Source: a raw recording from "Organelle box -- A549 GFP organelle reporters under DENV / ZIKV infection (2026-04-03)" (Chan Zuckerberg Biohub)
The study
Live A549 human lung adenocarcinoma cells, each well carrying one GFP-tagged organelle marker, were imaged in 3D every 6 h on a spinning-disk confocal, either uninfected (two replicate wells) or infected with Dengue or Zika virus. The collection allows organelle reporters and cell morphology to be compared across conditions.

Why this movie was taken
It is one uninfected control field (well B2) for the NCLN marker, one of 16 control fields from two wells; 9 Dengue and 9 Zika fields share the marker. Left: GFP-tagged NCLN, a marker for endoplasmic reticulum, as a maximum projection that may not span the whole cell depth, gamma 0.7, fixed contrast; the brightest parts can saturate. Right: label-free phase, one plane. 0.352 µm per pixel. Only 3 frames, at 0, 6 and 12 h after the first; later frames had no cells in focus and were cut. Cells can move, divide or detach unseen between frames. No correction for bleaching, drift or focus was added. No virus was added here; filming began a few hours after virus was added to the infected wells. Fields of one well may overlap. The field was not chosen for any event.

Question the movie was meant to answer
Without infection, how do the NCLN signal, cell shape and cell arrangement compare between frames over 12 h, if they change at all?

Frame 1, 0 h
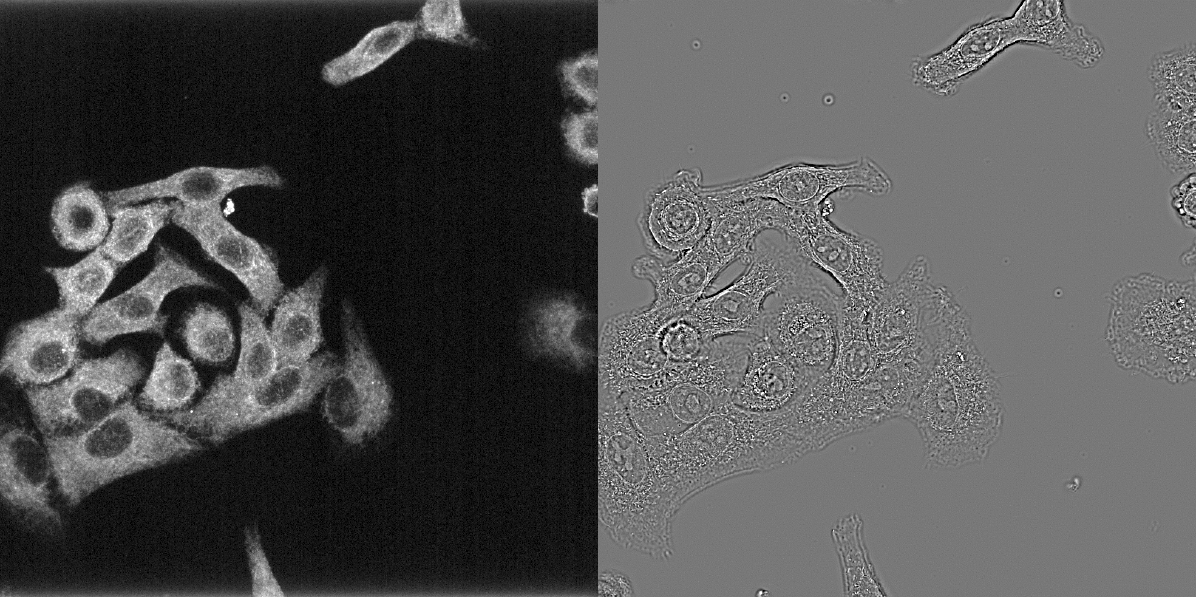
These are A549 cells, a lung epithelial cancer line, growing as a loose island with a few stragglers on otherwise bare substrate. NCLN (nicalin) is an ER membrane protein. In other work, it forms a complex with TMEM147 and NOMO that joins the ribosome-bound Sec61 channel and helps insert proteins with many membrane spans. Its GFP tag therefore traces ER, which is continuous with the nuclear envelope. Dengue and Zika are known to reshape ER membranes into replication sites, so this uninfected field shows how much ER and cell layout vary without virus.

At this point, the ER looks ordinary: NCLN fills the cytoplasm as a fine-grained haze, leaves nuclei dark, outlines some of them with a faint rim, and thins toward cell edges. Individual tubules and sheets are not resolved. Phase shows lamellae reaching past the NCLN signal and covering parts of the dark spaces inside the island, so those spaces are not all bare substrate; the thin margins probably hold little ER, or lie outside the projection. Most cells are flat or elongated, while a few are compact and rounder, probably less spread. No cell shows a clear mitotic figure. The saturated clump beside the island could be cell debris and says little about ER.

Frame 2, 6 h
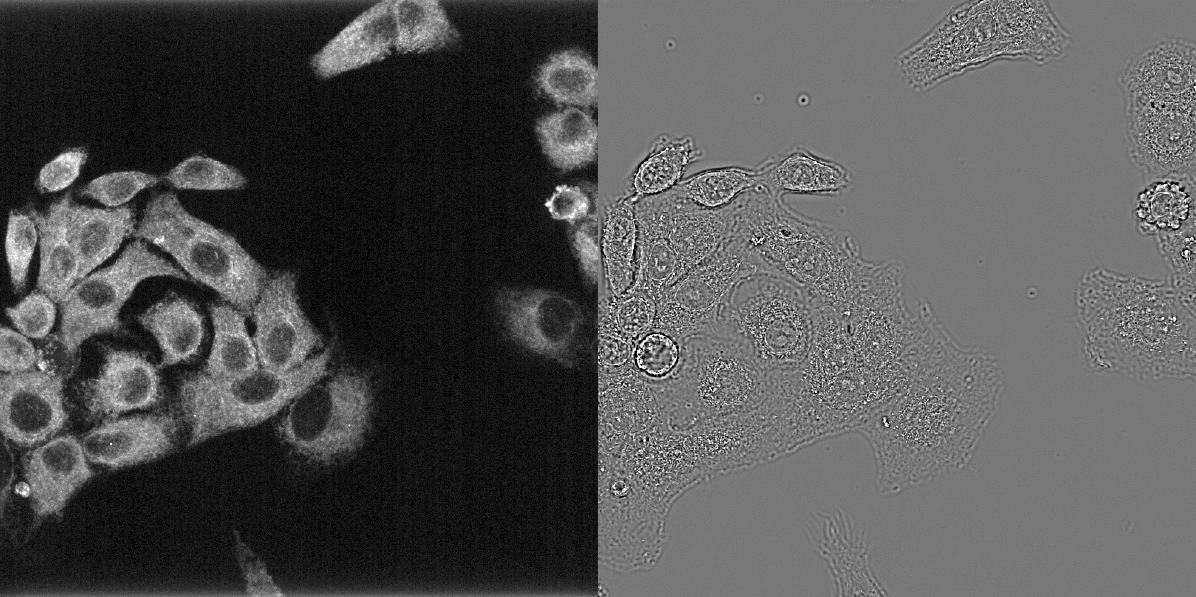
The island has probably gained cells by division while its ER stayed ordinary. Where one long cell spanned the upper edge, two small spindle-shaped cells now lie end to end, joined by a thin strand, as expected of sisters late in cytokinesis. Two compact cells flanking the former round cell's place may be its daughters, so it may have been about to divide rather than simply poorly spread. On the lower edge, two cells with nuclei of about 100 µm² replace one broad cell whose nucleus was about 160 µm². No division was caught, and migration could also explain these arrangements.

NCLN still surrounds a nucleus in each likely daughter, consistent with ER being shared out. Only the compact pair is clearly brighter, about 1.5 times the flat cells nearby, probably because it is thicker; the joined spindles are no brighter than those neighbours.

The upper straggler pair has broadened its contact, while the lower straggler has pulled back, leaving finger-like retraction fibres, and its visible NCLN has halved. A phase-bright round cell, on the same spot in the island since 0 h, shows little NCLN apart from bright specks beside it, so it is probably dying, or lies above the projection. The blebbed round cell at the far side may also be dying. The common sideways shift of about 9 µm is field drift, since debris moved too.

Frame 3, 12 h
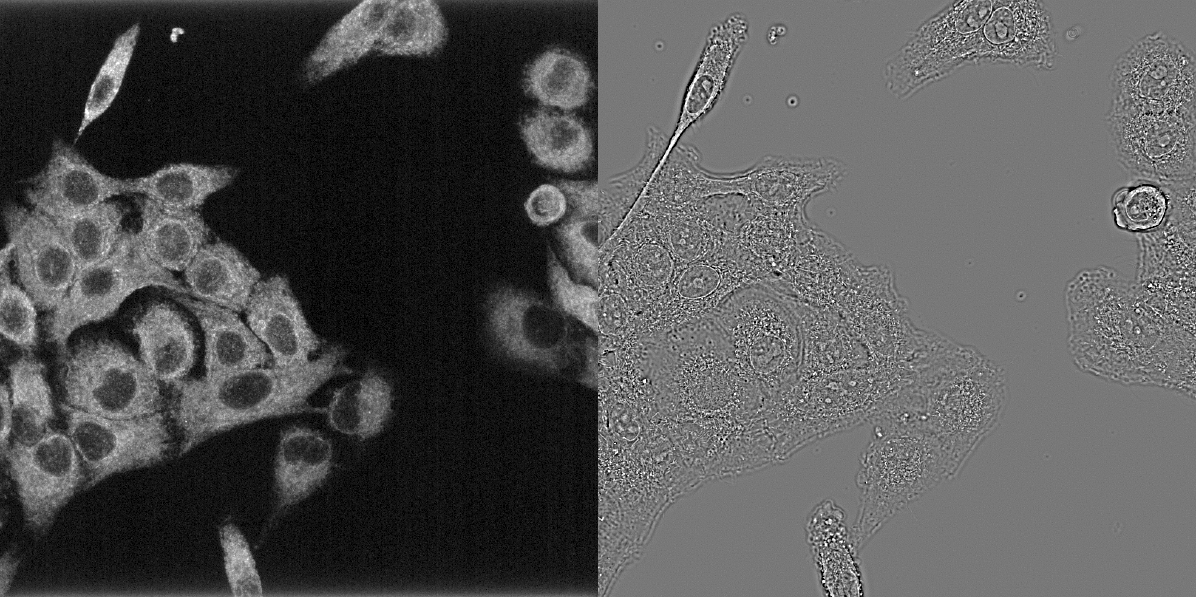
The island has become flatter while its ER stays ordinary. The likely sisters at the upper edge seem to have spread and joined it, although one of the two cells now there could instead be a former compact cell. Their NCLN signal has dimmed, but so has that of most flat neighbours, so this could be spreading, bleaching or focus rather than a change special to daughters. Their connection is now broader, so the earlier strand could have been a simple contact rather than a cytokinetic bridge.

The best new case for division is the dim lower cell: two similarly dim cells replace it, with nuclei about half to two-thirds of its former nuclear area, one of them lobed. At the island's outer edge two smaller cells lie where one long cell was, but each nucleus is about as large as the old one and a neighbour could have moved in.

A bright, narrow cell now projects outward, trailing a long process that leads back toward where a compact cell stood, probably a migrating cell with a slow-releasing rear. The lower straggler, if the same cell, has thickened and re-extended toward the island, and its visible NCLN has more than doubled. The phase-bright round cell inside the island is gone, perhaps detached. The blebbed cell is smoother but still round, so its fate is unresolved. Even without virus, shape and apparent NCLN brightness change substantially within 12 h.

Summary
These A549 cells probably divide, and they spread and move while their ER keeps the same overall layout. NCLN sits in ER membrane, where other work links it to insertion of multi-span proteins (PMC7505659), and its GFP tag shows where ER lies. At 0 h a loose island of mostly flat cells has NCLN throughout the cytoplasm around dark nuclei, thinning toward the edges. By 6 h small compact cells border its upper side, including two joined by a strand where one long cell had been, and two smaller cells replace one broad cell on the lower edge; all are probably daughters. The upper straggler pair has broadened, and the lower straggler has pulled back, leaving retraction fibres. By 12 h the island is flatter and two dim cells stand where one dim cell had been. A narrow cell trails a long process from the island, and the lower straggler has re-extended and looks compact and thick. Divisions are inferred from the arrangements, because 6 h gaps hide mitosis and allow migration or replacement.

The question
The movie answers this partly. In all three frames NCLN keeps a cytoplasmic, perinuclear pattern with no obvious large-scale ER reorganisation, though individual tubules and sheets are not resolved. Cell shape and arrangement change clearly: compact cells and a retracting straggler appear at 6 h, and flatter cells and an elongated cell at 12 h. The NCLN-positive area grows from about 28% to 35% of the field while its median signal falls about 8%; two other uninfected fields change the same way over 12 h. The most compact cells are brightest, and the lower straggler's visible NCLN halves as it retracts and flattens, then more than doubles when it thickens. Brightness alone is therefore a poor measure of NCLN amount, although thickness was not measured and the joined spindle cells were no brighter than flat neighbours. Bleaching, focus, drift and incomplete depth also limit comparisons. One field with three time points cannot define the normal range or show what either virus does.

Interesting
1. A cell inside the island keeps an NCLN-poor margin at 0, 6 and 12 h, although phase shows lamella there. Its ER may be held back from a thin, actin-rich zone. The margin is clear, but the cause is uncertain: the projection may miss the thinnest cytoplasm. Full-depth imaging with membrane, actin and microtubule markers would test this.

2. A dim lower cell with a nucleus of about 190 µm² at 6 h is replaced by two similarly dim cells at 12 h, with nuclei of about 100 and 130 µm², the larger one lobed. Daughters may inherit tagged NCLN level, or both may simply be thin. Confidence is moderate for division and low for inheritance. Imaging every few minutes with a nuclear marker and volume-corrected NCLN would test both.

3. One cell away from the island is already round with a lumpy edge at 0 h, is blebbed at 6 h and is smoother at 12 h, if it is the same cell. This is long for ordinary mitosis, and phase shows what looks like a nuclear outline each time, which argues against mitotic arrest; it may be dying or poorly attached. Confidence is low. A DNA marker with caspase and membrane-integrity dyes would distinguish these.

